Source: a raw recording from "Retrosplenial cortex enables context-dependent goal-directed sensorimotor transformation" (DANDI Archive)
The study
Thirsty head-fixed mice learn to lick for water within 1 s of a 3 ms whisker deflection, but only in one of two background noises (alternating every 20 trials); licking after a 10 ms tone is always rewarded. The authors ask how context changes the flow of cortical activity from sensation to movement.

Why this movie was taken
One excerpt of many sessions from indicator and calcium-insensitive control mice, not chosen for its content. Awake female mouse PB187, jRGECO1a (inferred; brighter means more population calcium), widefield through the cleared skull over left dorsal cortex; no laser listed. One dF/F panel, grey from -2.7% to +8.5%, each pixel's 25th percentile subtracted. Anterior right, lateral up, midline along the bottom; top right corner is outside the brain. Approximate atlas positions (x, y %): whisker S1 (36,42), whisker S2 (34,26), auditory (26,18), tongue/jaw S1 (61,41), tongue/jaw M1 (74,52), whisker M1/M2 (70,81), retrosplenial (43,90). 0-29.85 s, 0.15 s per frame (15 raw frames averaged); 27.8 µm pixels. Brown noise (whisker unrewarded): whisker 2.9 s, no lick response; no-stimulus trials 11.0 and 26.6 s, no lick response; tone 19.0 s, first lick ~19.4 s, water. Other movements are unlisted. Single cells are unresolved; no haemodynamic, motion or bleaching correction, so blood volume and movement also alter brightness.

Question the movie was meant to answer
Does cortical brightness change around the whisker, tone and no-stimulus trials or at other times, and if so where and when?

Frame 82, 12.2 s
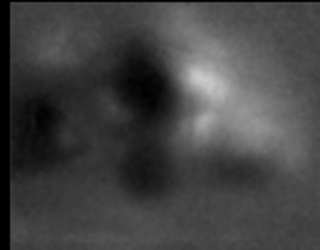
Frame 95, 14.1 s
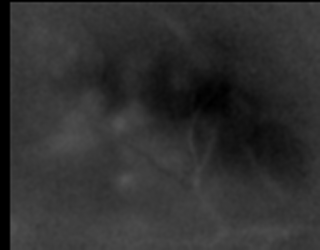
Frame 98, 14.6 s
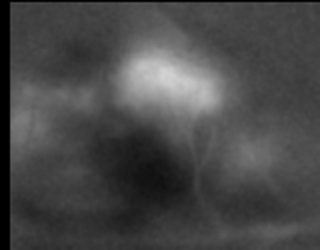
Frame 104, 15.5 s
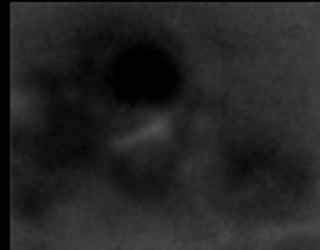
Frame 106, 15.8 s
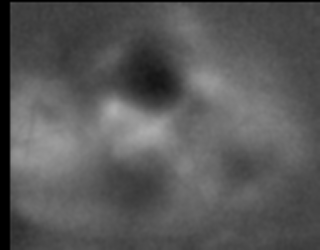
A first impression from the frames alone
Activity may circulate around a silent whisker-cortex core. Seen: at 13.5 s a bright crescent wraps the posterior and medial sides of a dark S1/S2 disc. At 15.3 s tongue/jaw S1 and a thin strip medial to the disc are bright. At 15.5 s only the strip survives beside a disc below the display limit. At 15.8 s the strip has widened into posterior/medial S1, and by 16.2 s the former hole is the brightest site. Around the tone, strong signal also moves from orofacial (19.1 s) to medial limb cortex (19.5-20.4 s) to posterior visual and auditory spots (21.3 s), skirting low whisker cortex. Inference: this could be a rotating or re-entrant wave with a whisker-cortex core; the notes treat these as separate area switches. Spiral waves in sensory cortex are known from other work. At 0.15 s per frame, unrelated sequential activations could look the same.

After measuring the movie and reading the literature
No clear circulation around whisker cortex
Activity on this mouse's brain surface seems to circle a dark whisker-touch patch, but in the flagged 2.7 seconds the patch lights up in 3 intervening frames and we could not tell the order of bright areas from chance, although a weak or very fast wave could have been missed.

The question was whether activity in the mouse dorsal cortex circulates around a silent patch of whisker cortex. The decisive test, on 100 Hz frames with body video, could not be run here.

The frames the reader described are real. At 13.5 s a dark disc near anterior whisker S1 is wrapped by a brighter crescent; at 15.5 s the disc is at the display floor beside a surviving strip; at 15.8-15.9 s the strip has widened; at 16.2 s the disc is the brightest measured site.

The frames between them change the story. In 3 of them the disc reaches 4-5% dF/F and outshines its surroundings, and over the clip it is among the more variable parts of cortex. A rotor needs a quiet centre.

Nor is circulation detectable. On a ring around the disc the bright direction reverses repeatedly. Net rotation is not significant (p 0.21 by shuffle, 0.07 by the stricter surrogates), no other centre does better than chance (p 0.90), and no phase singularity sits at the disc in frames 91-112. Power is limited: an injected rotor of 1% dF/F lasting only that window marks 3-4 of 19 frames, so a weak, brief or very fast wave is not excluded.

The impression has a plain likely cause. Before the tone, successive frames correlate at only 0.59, so activity changes nearly as fast as it is sampled. Vessel brightness runs smoothly, so frames are in order. Independent areas switching at this pace, averaged over 0.15 s and shown as selected stills, can be read as a circle. Why they switch so fast is unknown.

Two smooth sweeps remain. After the tone the ring pattern drifts clockwise by 249 degrees, which is unremarkable as the largest sweep of the clip (p 0.19); it is not kept by a tighter ring and does not repeat in the mouse's other tone trial. In another mouse, PB190, one two-second event sweeps 494 degrees (p 0.002 before correcting for six movies). There orofacial, limb and then whisker areas light in turn while the image corner flickers, which suggests movement, but a wave is possible. No other calcium movie has an unusual sweep, and the calcium-insensitive control shows an apparent net rotation (p 0.03), so that measure alone is weak evidence.

The passages I read of the source paper describe averaged sequences and zero-lag correlations, not rotation. The nearest paper opened reports local source, sink and saddle patterns in awake mouse cortex.

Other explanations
1. Rotating or spiral wave at whisker S1 in frames 91-109 (about 7%). For: the crescent, surrogate p 0.07. Against: the core lights up; no singularity there; no centre stands out.
2. Fast local or travelling waves aliased by 15-frame averaging, not a rotor (about 30%, overlapping with the best explanation). For: 9% of power above 2.5 Hz against 1-3% in the other 6.7 Hz movies. Needs the 100 Hz data.
3. Ordered area sequence during movement: orofacial, then limb, then posterior or whisker cortex (about 65% as the cause of the smooth sweeps only). For: seen once after the tone in PB187 and once in PB190 at 13.2-14.6 s, where the outside-brain corner also flickers, a possible sign of movement. Against: one event each, no body video, not repeated in the other tone trial of PB187 or in the 3.2 s after its two rewarded whisker trials.
4. A real wave circling whisker cortex in the PB190 event (about 15% for that event). For: 494 degrees in one direction, p 0.002. Against: one 2 s event in 6 movies, found by search; areas look fixed; ring contrast drops to 0.5 part-way, where the angle is poorly defined; the core lights to 2.8 by the end.
5. Blood volume, movement or dF/F artefact (about 5% for frames 91-109). Vessel changes are slow, but the tdTomato control shows apparent net rotation, and a partly similar seed map.
6. Frames out of order (under 1%).

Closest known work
Nearest opened: PMC10015011 (by keyword), voltage imaging of waking and awake mice; wakefulness has fewer plane/standing waves and more local source, sink and saddle patterns. Same: complex local patterns over mouse dorsal cortex. Differs: voltage, high speed, velocity-field analysis; spirals are cited from Huang 2010, not among its classified patterns.
PMC8055070 (opened by keyword): 0.5-4 Hz waves in anaesthetised mice; sources prefer primary somatosensory cortex. Differs: source, not rotor; anaesthesia.
PMC13313688 (source, opened by keyword): zero-lag seed correlations of the same areas; no rotation.
PMC8385384 (abstract only): optic-flow analysis of widefield calcium imaging.
PMC6244298 and PMC6401142 (abstract only): cortical spirals by electrode array and in a whole-brain model.
From memory, only a lead and not found in my searches: reports of spiral waves centred on somatosensory cortex in awake mice. Nothing is left as new in frames 91-109; the single PB190 sweep is an untested lead, and a spiral there would probably be a new case of a known kind.

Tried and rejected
Ring angle with shuffle, sign-flip and phase-randomised nulls. Joint phase randomisation keeps lagged structure, so its p of 0.09 does not test rotation; sign-flip ignores serial dependence (tone window p 0.011, one of five windows). Surrogates keeping zero-lag spatial pattern and spectrum, moving the centre, short injected rotors, seed maps in tdTomato, and coarser averaging. Withdrawn after checking: that the tone drift repeats in the other tone trial of PB187; a check suggested it from ring angles, but the frames show orofacial and limb areas together with limb outlasting. Withdrawn: that sweeps of 180 degrees or more are all ordinary; PB190 has one that is not. A check used a wrong time step for the laser movie; I use none of its time-based numbers. Optical flow was not run because peak jumps of 27% of the width per frame leave it no basis. Averaging 15 frames and selecting stills could both have produced the circular impression; the percentile subtraction changes the brightness zero but not the order of events.

